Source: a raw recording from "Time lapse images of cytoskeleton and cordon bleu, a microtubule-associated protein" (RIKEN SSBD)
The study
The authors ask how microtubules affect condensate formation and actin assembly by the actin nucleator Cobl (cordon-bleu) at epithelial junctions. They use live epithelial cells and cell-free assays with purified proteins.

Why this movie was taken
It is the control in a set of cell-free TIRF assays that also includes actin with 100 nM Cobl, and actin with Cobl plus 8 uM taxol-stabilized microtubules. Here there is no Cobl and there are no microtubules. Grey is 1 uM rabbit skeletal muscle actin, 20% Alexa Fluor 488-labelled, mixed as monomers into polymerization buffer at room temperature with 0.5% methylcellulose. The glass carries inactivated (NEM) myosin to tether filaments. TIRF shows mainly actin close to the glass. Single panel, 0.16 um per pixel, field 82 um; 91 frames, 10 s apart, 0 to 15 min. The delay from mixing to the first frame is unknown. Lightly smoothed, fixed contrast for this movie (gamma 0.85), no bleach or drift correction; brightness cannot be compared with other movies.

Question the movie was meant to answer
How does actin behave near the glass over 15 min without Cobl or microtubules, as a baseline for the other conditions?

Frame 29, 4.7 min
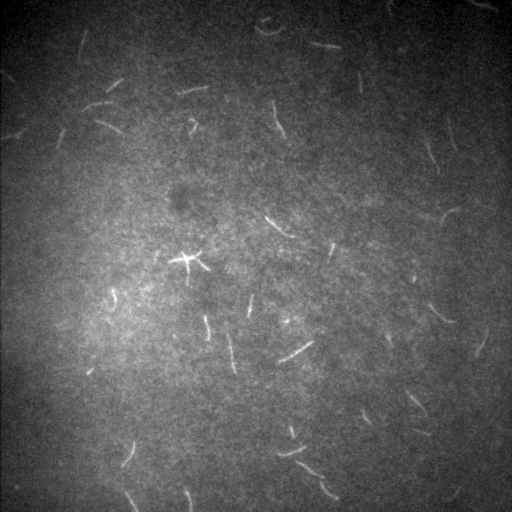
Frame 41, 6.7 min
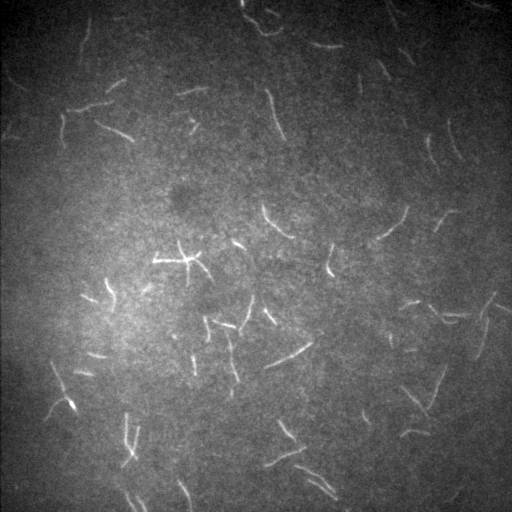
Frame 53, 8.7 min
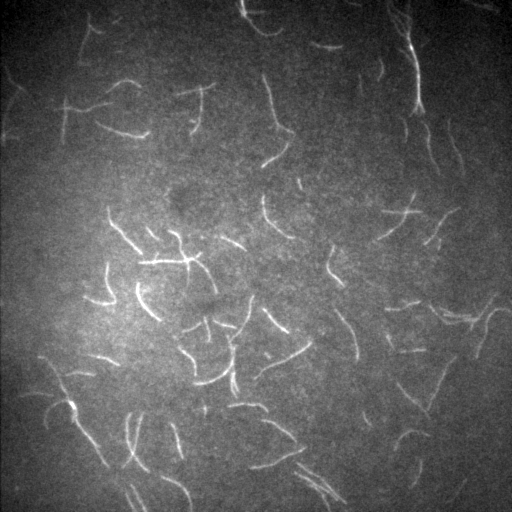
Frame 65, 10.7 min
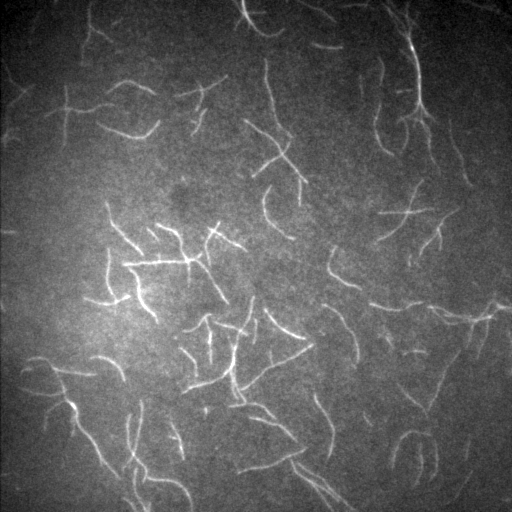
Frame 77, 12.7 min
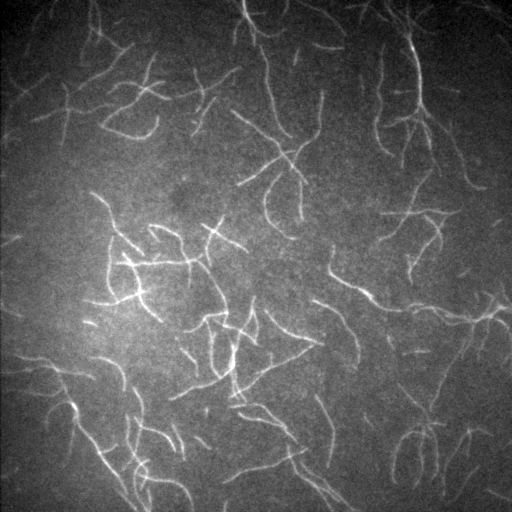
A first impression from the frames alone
The longest newly landed filaments get longer with time, roughly as expected for constant growth in solution since near the start. Filaments that appear within about 20 s measure about 6 µm by 4.7 min, 7-8 µm by 6.0 min, about 14 µm by 10.0 min and nearly 15 µm by 11.7 min. Dividing by the surface rate of about 1.2 µm/min puts their origin near, or up to about two minutes before, the first frame. If this holds, landing lengths act as a clock for early nucleation in solution and give a rough bound on the unknown mixing delay. They would also suggest that the surface tethers do not greatly slow growth. Arrivals of about 10-15 µm at 13-14.7 min fall at or below that line, as later nuclei or a slight slowdown would give. The estimate rests on a few filaments, and faster growth in solution would move the origin later.

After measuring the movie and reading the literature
Longest landing actin filaments get longer with time
In this control recording, the longest actin filaments that drop onto the glass from solution are longer the later they arrive, at about the pace filaments grow on the glass, but only two of four recordings clearly show that pace and the lengths are too scattered to serve as a clock.

Three tests the claim needs could not be run or came out against it. Growth in solution is not imaged, the mixing time is not recorded, and the edge slope matches surface growth in only 2 of 4 movies.

Actin mixed as monomers nucleates throughout the chamber, while TIRF shows only what reaches the glass. The first reader proposed that the longest arrivals lengthen along a line set by the growth rate, dating the first nuclei.

The trend is real in ctrl3 over the whole movie. A census checked with synthetic filaments gave 46 clean landings. The longest rise from 6.5 um at 3-5 min to 7.8, 11.8 and 13.6 um at 5-7, 7-9 and 9-11 min. The edge climbs at 0.9-1.2 um/min, near the surface rate of 1.12 (n=39). None of 256 clean landings in four movies reaches 10 um before 6 min, so the stated refutation is not met. Larger early objects are stars or branched bundles that arrive assembled. Three-frame averaging cannot make a rise of several um, and overlap rejection under-counts late long filaments.

Steady bulk growth with continuing nucleation is the likeliest cause. This is inferred.

Much counts against the stronger reading. Before 9.5 min no movie's edge beats shuffled times (p=0.13, 0.73, 0.55, 0.09 for ctrl3, ctrl1, ctrl2, cobl3). Over full movies binned maxima do in 4 of 4, but the 90% quantile in only 2 of 4. ctrl1's slope interval includes zero. ctrl2's edge rises at 0.50 [0.24-0.61] against 0.96 um/min on the glass, and its 5.6 um filament appears between frames 4 and 5, needing an origin near -4 min when the next longest point to +0.4. ctrl3's own origin is -0.9 or -2.6 min by two fits, with intervals of minutes. Surface rates of filaments that landed long rest on 1-4 per bin and scatter widely. ctrl1's early giant is two filaments. Annealing is not excluded.

The nearest paper opened, PMC4375888, already shows that NEM-myosin tethers leave barbed-end constants like those of untethered actin. What remains is landing length as a clock, not found in print in the searches made and not supported here as a method. The source paper could not be read. The result is an ordinary description of a control: landing, as well as surface growth, adds visible filament length.

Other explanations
(1) More landings and crossings late make the longest look longer. For: ctrl1's 14.4 um object at 6.3 min is two filaments, and before 9.5 min the trend does not beat shuffled times in any of 4 movies. Against: full-movie shuffles are beaten by binned maxima in 4 of 4, though by the 90% quantile in only 2 of 4. About 0.15 as sole cause.
(2) End-to-end annealing or bundling in solution adds length. For: stars and branched bundles arrive assembled. Against: growth alone accounts for the slope in 2 of 4. Not testable in one colour. About 0.1 as main cause.
(3) Carried-over seeds or pre-grown filaments. For: ctrl2's 5.6 um filament, absent in frame 4 and present in frame 5, while the next longest point to about +0.4 min. One filament: about 0.5 for it, 0.1 for the trend.
(4) Length-dependent capture by tethers and methylcellulose. Cannot set the slope alone; untested.

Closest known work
Nearest opened: PMC4375888 (passages). TIRF of single filaments on different tethers; barbed-end k_on 11 +/- 1 per uM per s on NEM-myosin vs 9.7 +/- 2 for actin alone (same work) and 11.6 (older reference). It already answers the tether part. What is left as new is only using lengths at landing to date nucleation, which these movies do not support as a method.
PMC10216264 (passages): PEG and sucrose change elongation rates, BSA not significantly; 35.9 nm/s in dilute buffer; no landing lengths.
PMC7809799 (passages): nothing on this.
PMC3189754 (abstract in search only, not opened): theory of nucleated polymerization with seeds.

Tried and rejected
A looser census was rejected because it picked up tip growth, sideways shifts and crossings. Skeleton length was replaced by half-maximum length along the path; a first synthetic test with filaments too dim was redone at measured brightness. One run returned nothing and was split. Composites were removed by eye in the three controls for a second fit; cobl3 events were not checked by eye, and the removal of the 13.6 um ctrl3 object is doubtful. Tests the claim needs that could not be run: growth in solution, annealing (needs two colours), recorded mixing time. Movies with microtubules were not opened.

